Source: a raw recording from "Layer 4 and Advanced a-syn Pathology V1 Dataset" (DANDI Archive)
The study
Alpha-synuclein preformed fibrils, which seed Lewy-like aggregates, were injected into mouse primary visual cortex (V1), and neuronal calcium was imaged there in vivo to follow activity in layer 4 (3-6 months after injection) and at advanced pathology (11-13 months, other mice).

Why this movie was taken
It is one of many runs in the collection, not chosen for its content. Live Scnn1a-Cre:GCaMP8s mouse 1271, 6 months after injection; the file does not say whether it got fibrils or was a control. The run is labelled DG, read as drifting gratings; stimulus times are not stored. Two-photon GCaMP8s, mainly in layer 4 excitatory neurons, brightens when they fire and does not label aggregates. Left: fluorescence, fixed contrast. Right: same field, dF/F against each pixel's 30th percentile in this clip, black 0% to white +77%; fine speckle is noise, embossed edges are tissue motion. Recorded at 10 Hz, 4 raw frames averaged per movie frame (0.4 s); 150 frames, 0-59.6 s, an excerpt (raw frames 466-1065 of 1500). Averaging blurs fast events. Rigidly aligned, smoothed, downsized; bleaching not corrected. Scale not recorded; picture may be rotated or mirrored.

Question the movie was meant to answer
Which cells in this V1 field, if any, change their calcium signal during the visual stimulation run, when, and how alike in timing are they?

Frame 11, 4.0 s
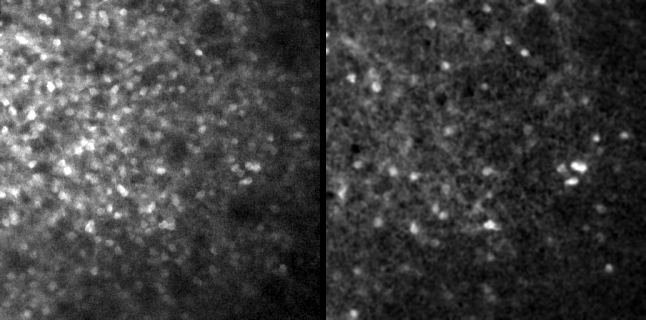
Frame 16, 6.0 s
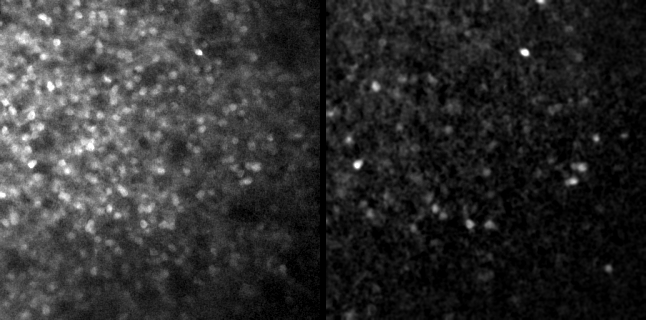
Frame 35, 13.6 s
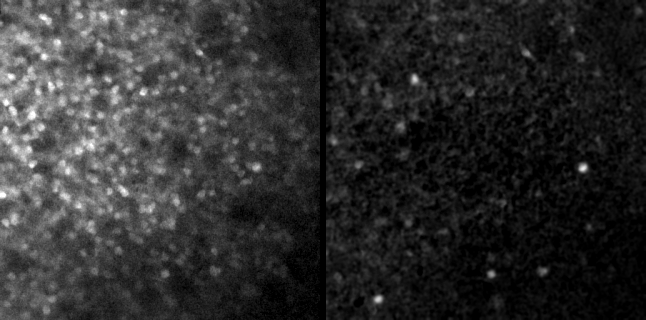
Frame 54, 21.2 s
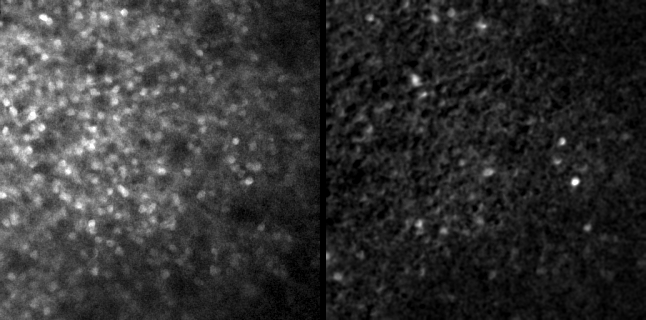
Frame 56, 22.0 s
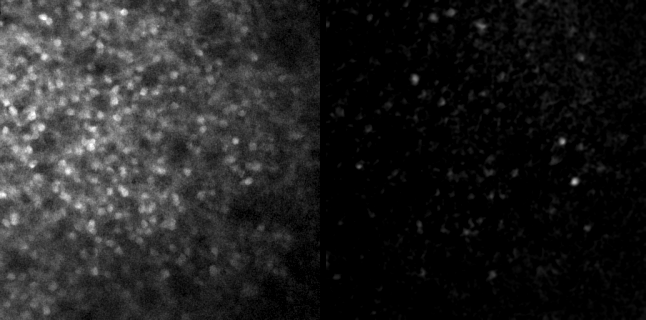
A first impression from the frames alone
One neuron fires in the gaps between volleys on its own 4 s grid, then goes silent. This cell peaks near 2.4, 6.8, 10.0, 18.8, 26.0, 30.4 and 34.4 s, mostly when neuropil is low. These times lie close to 2.4 s + 4 s steps, so it fills about seven of nine successive slots, whereas a typical cell joins two or three cycles. It is also weakly lit near 13.6 and 23.6 s, so the antiphase is not perfect. After 34.4 s it is not clearly seen again. Possible causes are a stimulus-offset response, a delayed preferred phase, or release from inhibition. The stop could reflect changed excitability or state, or a focus change. Timing is seen; cause is inference.

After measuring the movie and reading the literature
One cell fires between its neighbours' visual volleys
In one mouse's visual cortex, one cell of 308 measured brightened about two seconds out of step with the four-second rhythm of the field for 36 seconds, then lost that timing while still firing now and then; it may be an ordinary stimulus-offset cell, but the stimulus times needed to tell are missing.

The deciding test could not be run: stimulus times are not stored, so nothing here can be aligned to grating onset or offset.

Most cells in this field brighten together about every 4 s, presumably as gratings come and go. One cell, of 308 measured, does not. It brightens at nine times between 2.4 and 34.4 s that fill eight of nine slots of a 4 s grid. Its 4 s component runs 1.8 s behind the field, steady across three 12 s windows. It is the only antiphase cell among 277 well-modulated ROIs before any neuropil subtraction. Ring size and display clipping do not make it: pixels of the cell that never clip still show it. Thinning the frames does not change it.

Several results narrow the claim. 'In the gaps' is loose: with a lower peak set, six of ten peaks lie where the field is below its local mean, and two events overlap volleys. The raw coherence alone is not rare in unrelated movies (14 of 963 cells), and after subtraction unrelated cells reach 0.63 against its 0.64, though none of 1,926 cell-windows equals it. The interval test gives p=0.014 without correction for choosing the cell by eye.

'Goes silent' is wrong. The cell fires a full-size event at 48.4 s and a smaller one at 50.4 s. What is lost after 36 s is the locking: coherence falls to 0.05 while the field keeps 0.60, and almost no matched cell falls as low (0 of 112 and 1 of 42). Neighbouring baselines stay steady and image structure shows no step, but the lit outline shrinks, so a small depth change is possible. The excerpt shows 60 of 150 s, so the locking may return outside it.

The leading explanation is an offset or blank-driven cell, at about 0.45. Delayed drive within an unknown stimulus cycle and irregular firing that happened to fit the grid remain serious rivals. Nothing bears on fibrils; the injection group is unknown.

None of five other movies repeats it, but only two have a clear 4 s cycle and the same field could not be found again. The record reports no single cells, and no paper was found. Suppressed-by-contrast and OFF cells are described in mouse V1, so this is one unaligned example of a known kind. The stimulus log and all 1500 frames would settle it: an offset cell should move with grating duration.

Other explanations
1. Delayed drive: off-centre receptive field or late part of an unknown stimulus cycle. For: only lag is measured. Against: no stimulus record to test it. About 0.2.
2. State- or movement-driven irregular firing that chanced to fit the grid. For: lapse after 36 s, post hoc choice, 0.63 seen by chance elsewhere. Against: three windows agree; 0 of 1,926 cell-windows reach 0.64. With 308 cells the 95% upper limit still allows about 0.5 such cell at any phase. About 0.25.
3. Two overlapping cells with different timing. Lobes correlate 0.87, 0.71 high-passed. About 0.07.
4. Neuropil over-subtraction or display clipping. Against: raw and never-clipped footprint pixels keep the antiphase; the method does expose such a case in rec_16239350. About 0.03.
5. Focus change for the lapse only (about 0.15-0.2). For: the lit profile shrinks from oval to core, baseline -18%. Against: nine nearest ROIs -5% to +0.6%, no step in local or whole-field structure at 36 s, shifts <0.5 px, full event at 48.4 s.
6. Fibril pathology: untestable, injection group unknown. No support.
Pure suppressed-by-contrast, inside the leading class, is less likely: discrete rises, not a plateau with dips.

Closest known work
Nearest: PMC7591255 (opened). Drifting gratings with SST, VIP and pyramidal lines by layer in mouse V1; says 1-5% of visual neurons are long reported as suppressed by contrast, and finds this common in VIP cells and rare in its other lines, which include layer 4 Rorb. Same: cells less active during gratings than blanks. Differs: stimulus-aligned populations. Left as new: only one gap-locked cell whose locking lapses after 36 s, without stimulus alignment.
PMC9072422 (opened): 55% of classified V1 cells OFF, from sparse bright and dark patches, not grating offset.
PMC7092962 (opened): grating responses by depth including layer 4; passages searched say nothing of offset cells.
PMC6971207 (opened): Scnn1a layer 4 imaging; response falls over days, not seconds.
PMC7237886 (opened) and PMC6098074 (opened): gratings, no offset-cell passage found.
PMC8643497 (opened): cortical dysfunction after striatal fibril injection; no visual gap firing in passages searched.

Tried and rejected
- Over-subtraction, ring choice and clipping as source: rejected. The 30-pixel rim mask in a check (coherence 0.30) was replaced by an event-footprint mask because it was chosen by brightness, not by the event.
- Silence after 34.4 s: rejected.
- Field-wide focus loss: not supported.
- Max-over-cells random-phase null: discarded as invalid, since phase randomising preserves power at the tested frequency; its p=0 is not used. Replaced by cells from other movies.
- Other antiphase cells: (253,144), (38,203), (90,66) and (99,115) pass 0.4 only after subtraction, mostly full subtraction; not counted.
- Frame averaging as a source of a 4 s cycle: every second frame gives 0.52 and 0.53.
- Re-finding the cell in the mouse's other runs: failed.

